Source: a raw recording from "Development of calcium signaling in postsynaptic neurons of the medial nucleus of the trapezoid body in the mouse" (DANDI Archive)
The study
The authors image calcium in MNTB neurons, auditory brainstem cells each driven by a giant glutamatergic synapse (the calyx of Held), in slices from mice aged one day to three weeks. Hearing begins at about day 12. Receptor agonists or trains of electrical stimuli are given.

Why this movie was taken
It is one of many recordings made to compare calcium signalling through different transmitter receptors across ages. Here AMPA, an agonist of AMPA-type glutamate receptors, is applied to a slice from a male mouse at postnatal day 14; the time and dose are not stored. Widefield GCaMP fluorescence brightens as calcium rises. Left: fluorescence at fixed contrast, not corrected for bleaching. Right: dF/F against the first 40 s, with a rough linear bleaching correction set by the last 40 s (black -8.7%, dark grey no change, white +26%). The movie has 100 frames, about 6 s apart, from 0 to 594.9 s; every second raw frame is shown, so brief events may be missed. Pixels are binned 4x4. Motion is not corrected: paired light and dark edges suggest tissue movement, darkening cells may be bleaching, and bands or uniform shifts may be optical. Scale is not recorded. The recording was not chosen for its content and may be uneventful.

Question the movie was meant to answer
Does calcium change in MNTB neurons at this age when AMPA is applied, and if so in which cells, when and for how long?

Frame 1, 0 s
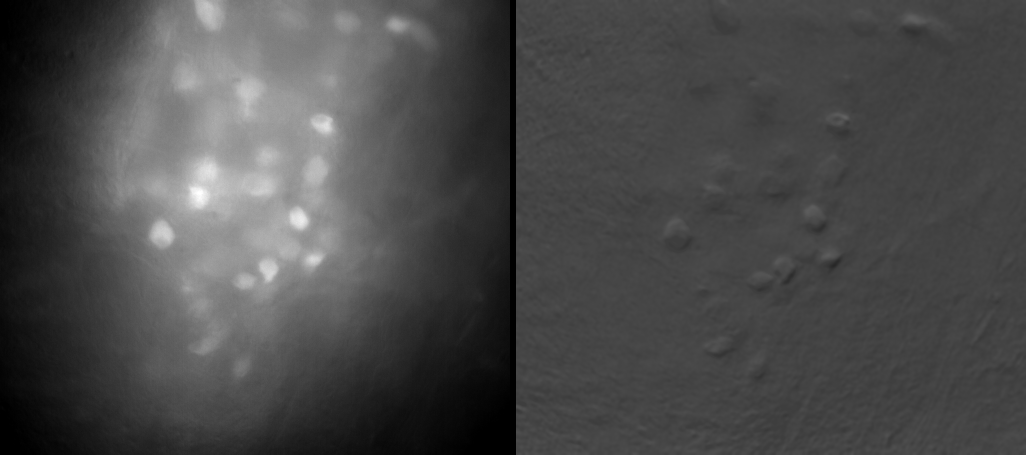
The principal neurons of the MNTB relay sound timing in the auditory brainstem. Each is driven by one calyx of Held, whose glutamate opens AMPA receptors on the cell body, and the neuron in turn sends glycinergic inhibition to other auditory nuclei. At postnatal day 14, about two days after hearing begins, other work shows these neurons shifting toward fast GluA4-rich AMPA receptors and strong potassium currents that keep spikes brief. Bath AMPA bypasses the calyx's release machinery, asking whether receptor activation still raises calcium in the postsynaptic cell, either directly through calcium-permeable receptors or through voltage-gated channels opened by depolarization. Stores, pumps and buffers would then shape how long calcium stays high.

Here about twenty GCaMP-bearing somata, rounded and compact as principal cells are, stand out from a diffuse glow that probably comes from out-of-focus cells and neuropil. Their unequal brightness probably reflects GCaMP expression and depth as much as resting calcium. The neurons appear to be at baseline: dF/F is near zero nearly everywhere, and the faint paired light and dark rims around several somata suggest slight tissue displacement rather than calcium entry. This frame belongs to the 40 s reference period, so it cannot itself reveal whether calcium was already raised.

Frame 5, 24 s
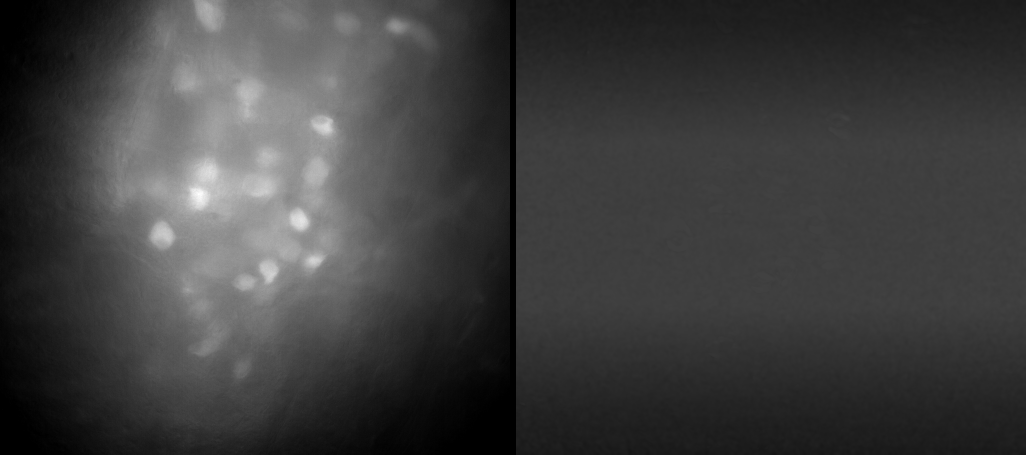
The principal neurons remain at baseline, with no soma showing a calcium rise: each cell body matches its surroundings in dF/F and keeps its relative brightness from 0 to 24 s. The paired rims flipped sides between 0 and 6 s and then faded almost completely by 18 s, as expected if the slice shifted slightly and settled. That supports the earlier reading of displacement rather than calcium entry. The dimming across the top and bottom of the field at 24 s crosses cells and empty tissue alike in straight bands, so it is optical and not a fall in calcium.

The quiet suggests that AMPA has probably not yet reached the cells, and that these neurons are not producing large, slow spontaneous calcium events. Spiking could still go unseen, because brief mature action potentials may admit little calcium and sampling every 6 s would miss short transients.

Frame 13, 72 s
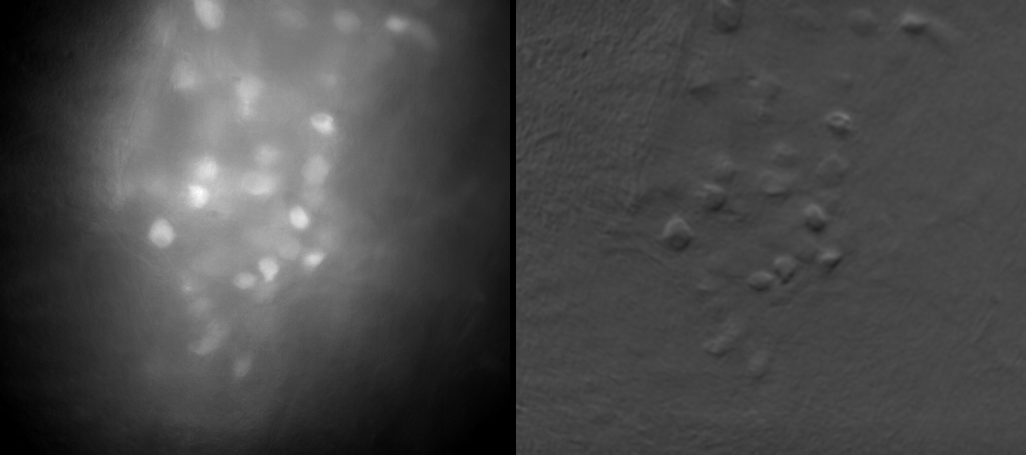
The slice is drifting, and the principal neurons still give no clear calcium response. From 30 to 72 s, nearly every soma gains a light rim on one side and a dark rim on the opposite side. The rims strengthen steadily and point the same way in all cells, and the somata shift slightly toward their light sides. Fibre-like texture in the cell-poor tissue beside the nucleus takes on the same relief, which calcium entry into neurons would not explain. My earlier idea that the slice had settled was therefore wrong: at 24 s it was probably just near its average reference position.

A few somata, including two dim ones at the edge of the cluster, look faintly lighter across most of their area by 66 to 72 s. That could be a small calcium rise of a few percent, but a focus change would look similar. The drift might come from a change in perfusion, or from early swelling as AMPA drives sodium, chloride and water into cells; neither can be told from these frames.

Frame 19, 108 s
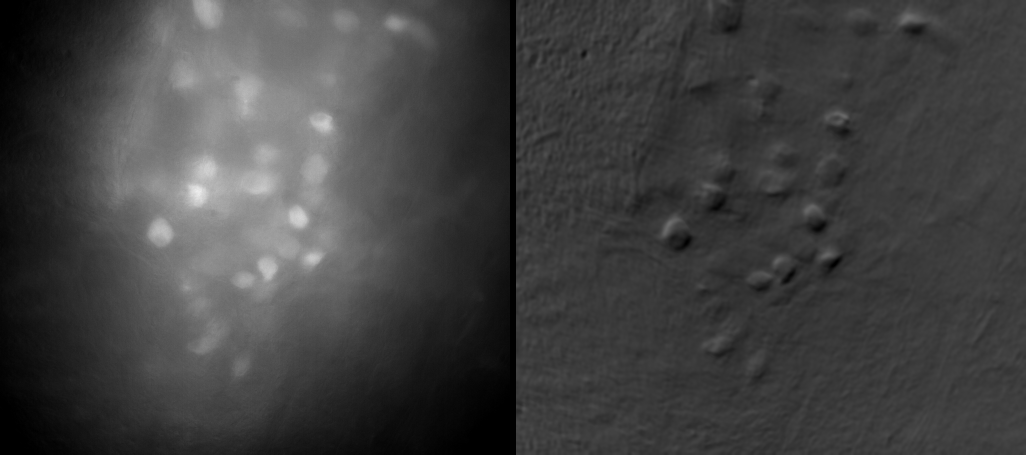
The principal neurons still show no calcium rise that can be separated from tissue movement. Little changes from 72 to 84 s. Between 84 and 90 s the slice shifts sideways as well as along its earlier path, so the somata's light and dark rims turn together toward a diagonal, and the relief in the cell-poor tissue sharpens too. The shift then wavers, stronger at 96 and 108 s than at 102 s, rather than growing steadily.

No soma brightens as a whole. Several cell bodies instead turn slightly darker than their surroundings, which weakens the case that the faint lightening at 66 to 72 s was the start of a response. The whole field also dims by a few percent, cells and neuropil alike, more than a fall in neuronal calcium would readily explain; bleaching, focus or illumination are likelier.

AMPA has probably not yet reached effective levels, though a small response hidden by the motion cannot be excluded. The abrupt, shared shift looks more mechanical than like gradual swelling.

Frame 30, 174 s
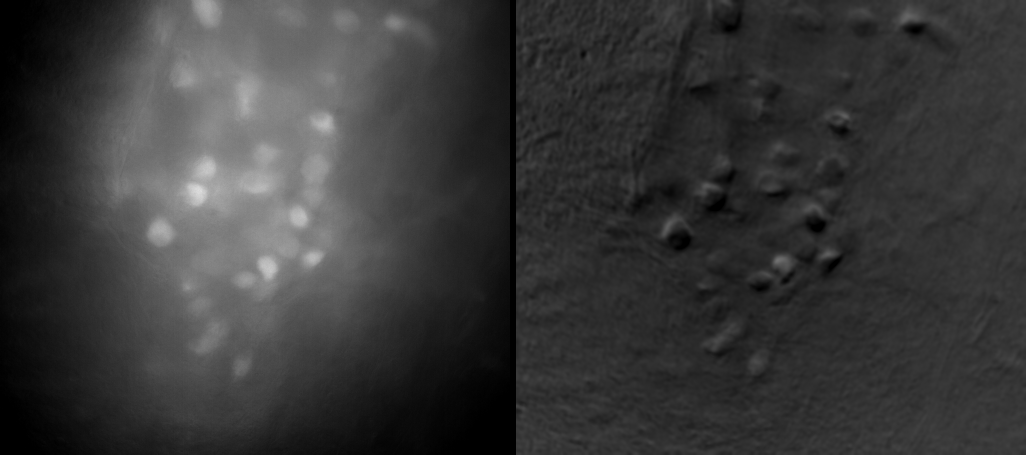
One principal neuron in the lower row of the cluster is probably taking up calcium while its neighbours stay quiet. From about 126 to 174 s its light rim broadens into a patch covering most of the cell body. Once the slice's shift is allowed for, this soma gains about 2% over the tissue around it, while its immediate neighbour, under the same shift, gains nothing. Displacement alone therefore does not account for it, though a local focus change or an overlapping cell could still contribute. The slow climb over tens of seconds suits a gradually depolarizing or leaking cell as well as the first traces of agonist. Two dim somata at the cluster's far end look light too, but they gain nothing beyond the shift.

The other cells keep rims in the same direction, so the slice has mostly held its displaced position. Somata and neuropil dim together, most clearly at 162 and 174 s and somewhat more within the nucleus than beside it. Bleaching faster than the linear correction assumes, or a focus or illumination change, is likelier than coordinated calcium loss. A nucleus-wide AMPA response is not evident; any response is so far confined to single cells.

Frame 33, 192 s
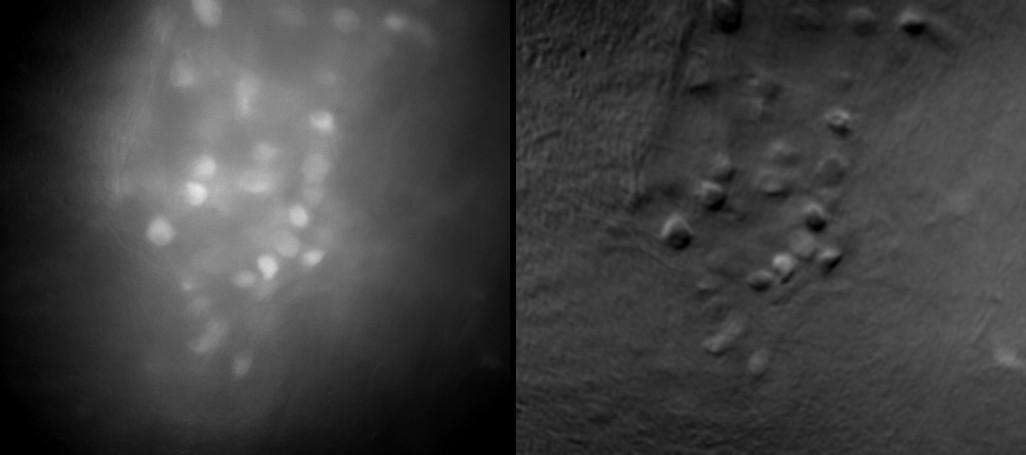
AMPA is probably beginning to reach the slice, because one principal neuron now shows the first convincing calcium rise. This soma, in the lower cluster near the edge facing the cell-poor tissue, is slightly darker than its surroundings through 186 s, then lightens across its whole cell body by 192 s and stands out in raw fluorescence. Its neighbours keep the same light and dark rims, so displacement does not explain it. Calcium-permeable AMPA receptors, depolarization-opened calcium channels or both could carry the entry.

The tissue on that side of the nucleus also brightens, from about 186 s and more clearly at 192 s, with a compact patch at the far edge rising most. Out-of-focus cells or neuropil may be responding as agonist arrives from that side; stray light or an illumination change could add to the diffuse part, but not readily to the single soma. The lower-row neuron that began rising earlier gains a little more. Most other principal neurons show no whole-soma rise, so recruitment is just starting or these cells respond weakly.

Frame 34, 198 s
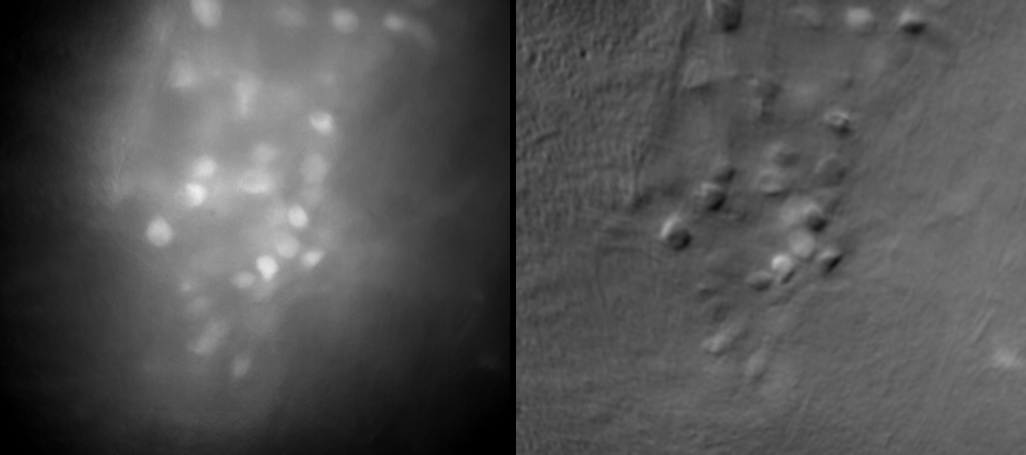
More principal neurons are now joining the calcium rise, consistent with AMPA reaching effective levels across the nucleus. Between 192 and 198 s, a soma in the row farthest from the cluster's tip goes from near its surroundings to light across its whole cell body. The round soma in the lower cluster, which rose first, brightens further. Beside it a broad, soft-edged patch appears next to a neuron that keeps its light and dark rims, so this is probably an out-of-focus cell or dendrites filling with calcium. A fainter diffuse patch also appears higher in the nucleus.

Recruitment is uneven: several of the brightest somata still show only displacement rims. They may receive agonist later, have fewer receptors or clear calcium better, or movement may mask a small rise. The lower-row neuron gains slightly more. The whole field is now lightening as well, but not all at once: the side facing the first responder leads, about 5% up, while the opposite side has risen only about 1%. Such a lag suits agonist spreading through tissue that contains responding cells and neuropil, and a change in lamp brightness would not readily produce it.

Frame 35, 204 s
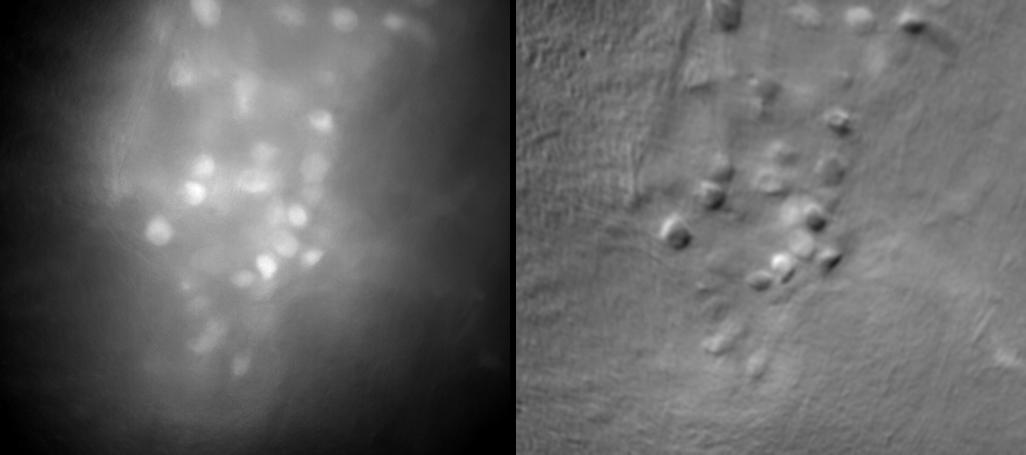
The AMPA response is spreading, both among principal neurons and through the tissue around them. Between 198 and 204 s, a second soma in the row farthest from the tip lightens across its body, beside the one that rose earlier. The soft-edged source in the lower cluster strengthens and becomes more distinct in raw fluorescence, favouring a slightly out-of-focus soma over dendrites alone. The lower-row neuron barely gains, and its dark crescent shows that displacement still shapes how it looks.

The earliest responder, the round lower-cluster soma, is still clearly brighter than its surroundings but has stopped gaining on them, and the first far-row soma has slipped slightly. Entry may already be meeting clearance, receptor desensitization or spike block in these cells.

The whole field lightens strongly, from about 3% to 7%, with the side opposite the first responder still lagging. Signal is being added most over the nucleus, while the bright somata gain little contrast of their own. Calcium rising in deeper, unfocused cells and neuropil would do this; an illumination change should have raised the bright cells in proportion. Many of those bright neurons still show only displacement rims.

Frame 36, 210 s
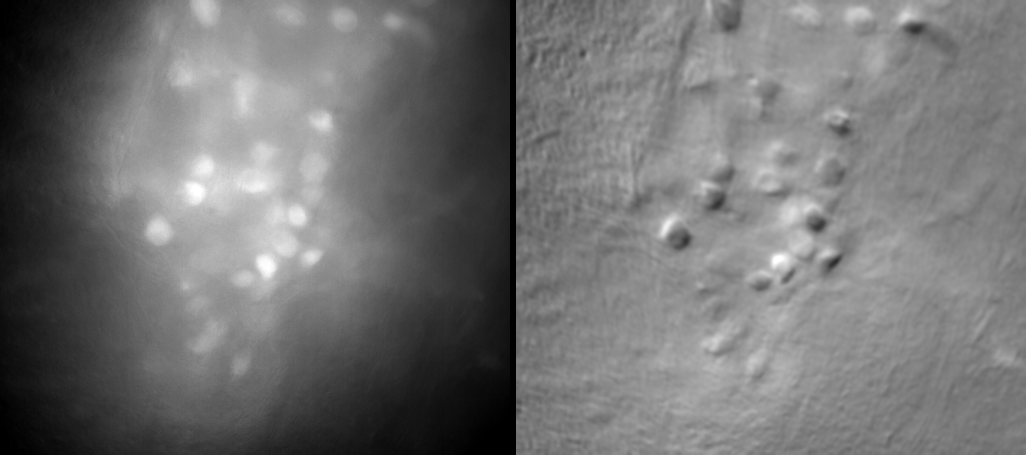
The AMPA response is now growing mainly in the unfocused tissue of the nucleus rather than in the sharply seen cell bodies. Between 204 and 210 s the field rises from about 7% to 10% above its starting level, most in raw fluorescence over the nucleus, and the side that had lagged is catching up. Deeper principal neurons and neuropil filling with calcium are the likeliest source, since scattered light spreads their signal widely in widefield imaging, even into the cell-poor tissue [PMC7647397]. A brighter lamp is a poor fit, because the bright somata would have gained contrast in proportion and they have not.

Among individual cells, the second far-row soma climbs slightly further, but no new neuron begins. The round soma and the first far-row soma lose some of their excess over the brightening surroundings, while the soft-edged source and the lower-row neuron change little. Many bright neurons, including the large one at the nucleus edge, keep the same displacement rims, so their own response is small, absent or masked. Light from deeper tissue should not be counted as calcium in each soma above it.

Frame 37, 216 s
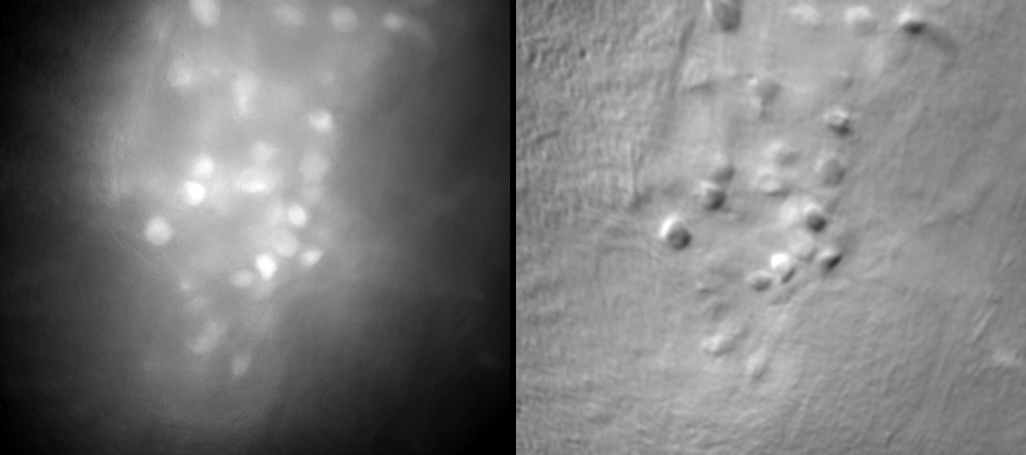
The tissue-wide calcium response keeps building, although no further principal neuron joins it as a distinct cell between 210 and 216 s. The field rises from about 10% to nearly 12% above its starting level, and the side that lagged at first has now caught up. That order, one side leading and the other following within a few frames, fits AMPA spreading across the slice into tissue full of deeper cells, dendrites and perhaps glia. The glow crosses the nucleus border because scattered light does not respect it, and the somata there do not stand out more because the added light comes from outside the focal plane.

The earliest responders are beginning to lose ground. The round lower-cluster soma and the first far-row soma have each given up roughly a third or more of their peak excess over their surroundings, as extrusion or desensitization would produce, though bright surroundings also reduce contrast. The second far-row soma holds, and the soft-edged source slips a little. The large soma at the nucleus edge and the pair beside it show no resolvable response of their own. That the signal is due to AMPA remains an inference, since the application time is unknown.

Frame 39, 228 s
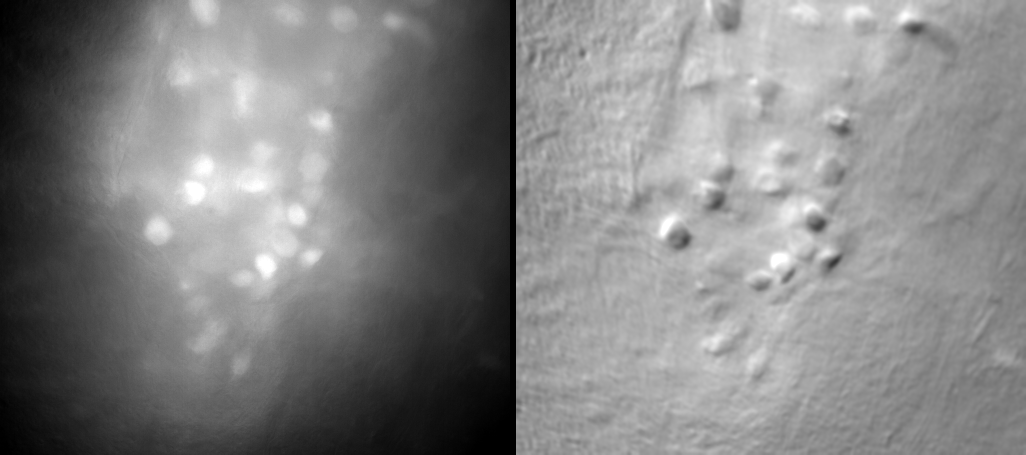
The nucleus-wide calcium rise is levelling off while the first cells to respond recover. Between 216 and 228 s the field creeps from about 12% to 13% above its starting level and flattens; compared with 186 s, raw fluorescence is up some 17 to 19% over much of the nucleus and about 10% in the cell-poor tissue on the side that rose first. Entry into deeper neurons and neuropil is therefore probably coming into balance with clearance.

The round soma in the lower cluster and the first far-row soma have now lost about half or more of their peak excess over their surroundings. Pumps and exchangers outpacing a declining entry would do this, perhaps as AMPA receptors desensitize, although the brighter surroundings also lower contrast. The second far-row soma stays near its peak, so the cells follow different courses. The soft-edged neighbour fades a little, and the lower-row neuron has also slipped from its highest level.

No other soma joins. The large edge neuron and the nearby pair keep the same rims. The lopsided, nucleus-centred glow, with no matching gain in these bright cells, is what calcium in unfocused tissue should look like, and not what a brighter lamp would give.

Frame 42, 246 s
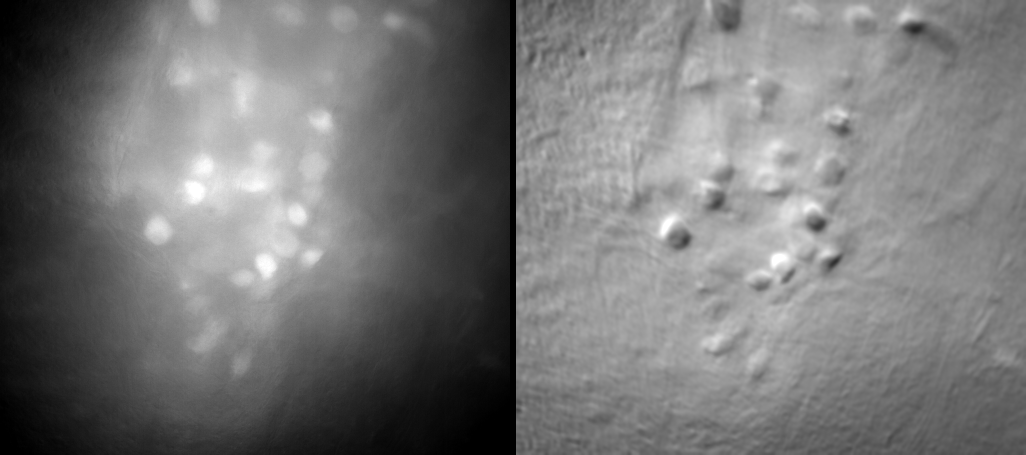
The tissue-wide calcium response is past its peak but still high, and the first responders go on recovering. From 228 to 246 s the middle of the nucleus falls only about one percentage point, from 13 to 12%. The stronger dimming at 246 s lies in straight bands across the top and bottom of the field, so it is optical and says nothing about calcium in the cell-poor tissue.

The round lower-cluster soma and the first far-row soma keep losing excess over their surroundings, the latter to little more than a tenth of its peak, and the second far-row soma has started down as well. These cells shed their load within about a minute while the diffuse glow barely declines. In the small group seen clearly, entry has probably weakened or extrusion caught up; the glow may average many cells that were recruited later or recover more slowly. The lower-row neuron and its soft-edged neighbour change less, so a plateau of entry matched by extrusion is possible there, although part of the lower-row cell's bright patch and dark crescent is displacement. No soma begins a new rise.

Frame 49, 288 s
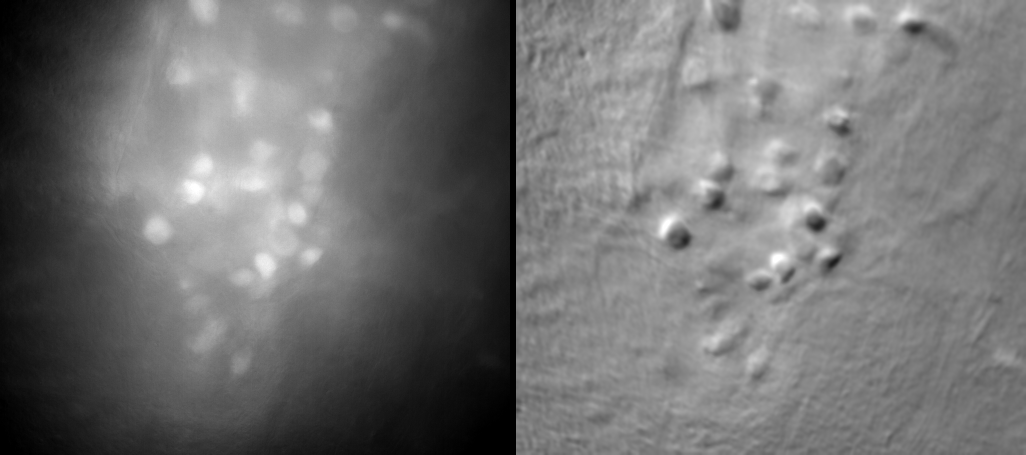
The tissue-wide calcium elevation is declining slowly, and the first responders complete their return. Between 246 and 288 s the middle of the nucleus eases from about 12 to 10% above its starting level. The round lower-cluster soma and the first far-row soma sink to about the level of their surroundings, roughly 80 to 90 s after they rose; their own calcium load has therefore largely been cleared, while deeper tissue stays raised. Continuing agonist with partly desensitized receptors, or slow removal of AMPA, could sustain such a tail.

The soft-edged source stays light. The lower-row neuron slips further, though its bright patch and dark crescent look almost unchanged because displacement draws much of that pattern; the large edge neuron shows the same pairing without a response of its own. The two dim somata at the cluster's tip look light as well, but allowing for the shift they gain nothing over their surroundings, so movement rather than calcium explains them.

At 288 s a soft dark spot appears beside them where no soma is resolved. A passing shadow or an unfocused structure is likelier than a neuron losing calcium.

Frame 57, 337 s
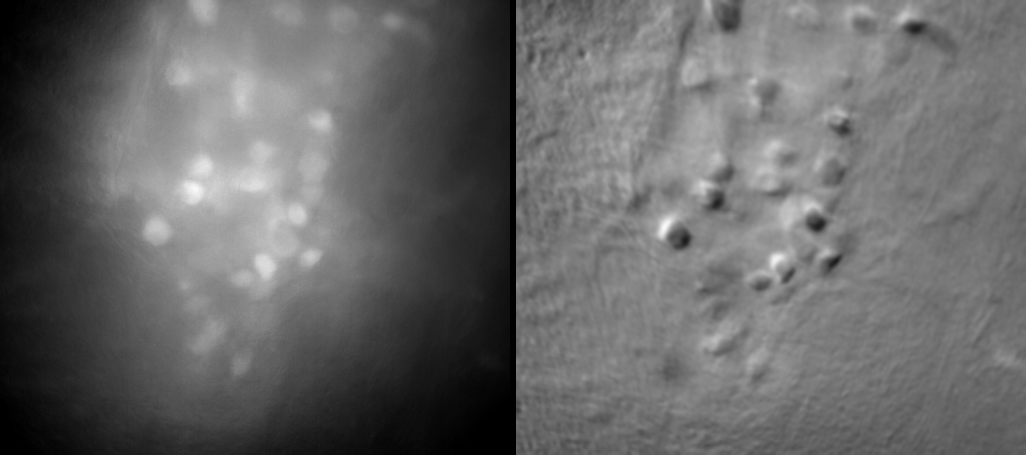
The tissue of the nucleus holds its calcium elevation from 288 to 330 s, with the field near 10% above its starting level and almost flat. Entry and clearance in deeper cells and neuropil may be near balance, more than two minutes after the first cell rose, although bleaching makes the true slope uncertain. No resolved soma starts a new rise, and none shows repeated transients, so there is no sign at this sampling of oscillations. The round soma and the first far-row soma stay at or slightly below their surroundings, as recovered cells would. The soft-edged source remains light; persistent calcium entry balanced by extrusion is possible, but a lasting shift in focus would look the same.

By 337 s somata, neuropil and the cell-poor tissue all dim together, and the slice slips back slightly toward its original position. A mechanical or illumination change at that moment is likelier than every compartment clearing calcium at once. The two somata at the tip fade with this background.

The soft dark spot beside them stays in place throughout, so my passing-shadow reading at 288 s was wrong; stationary unfocused material is likelier, and there is still no soma there to report calcium loss.

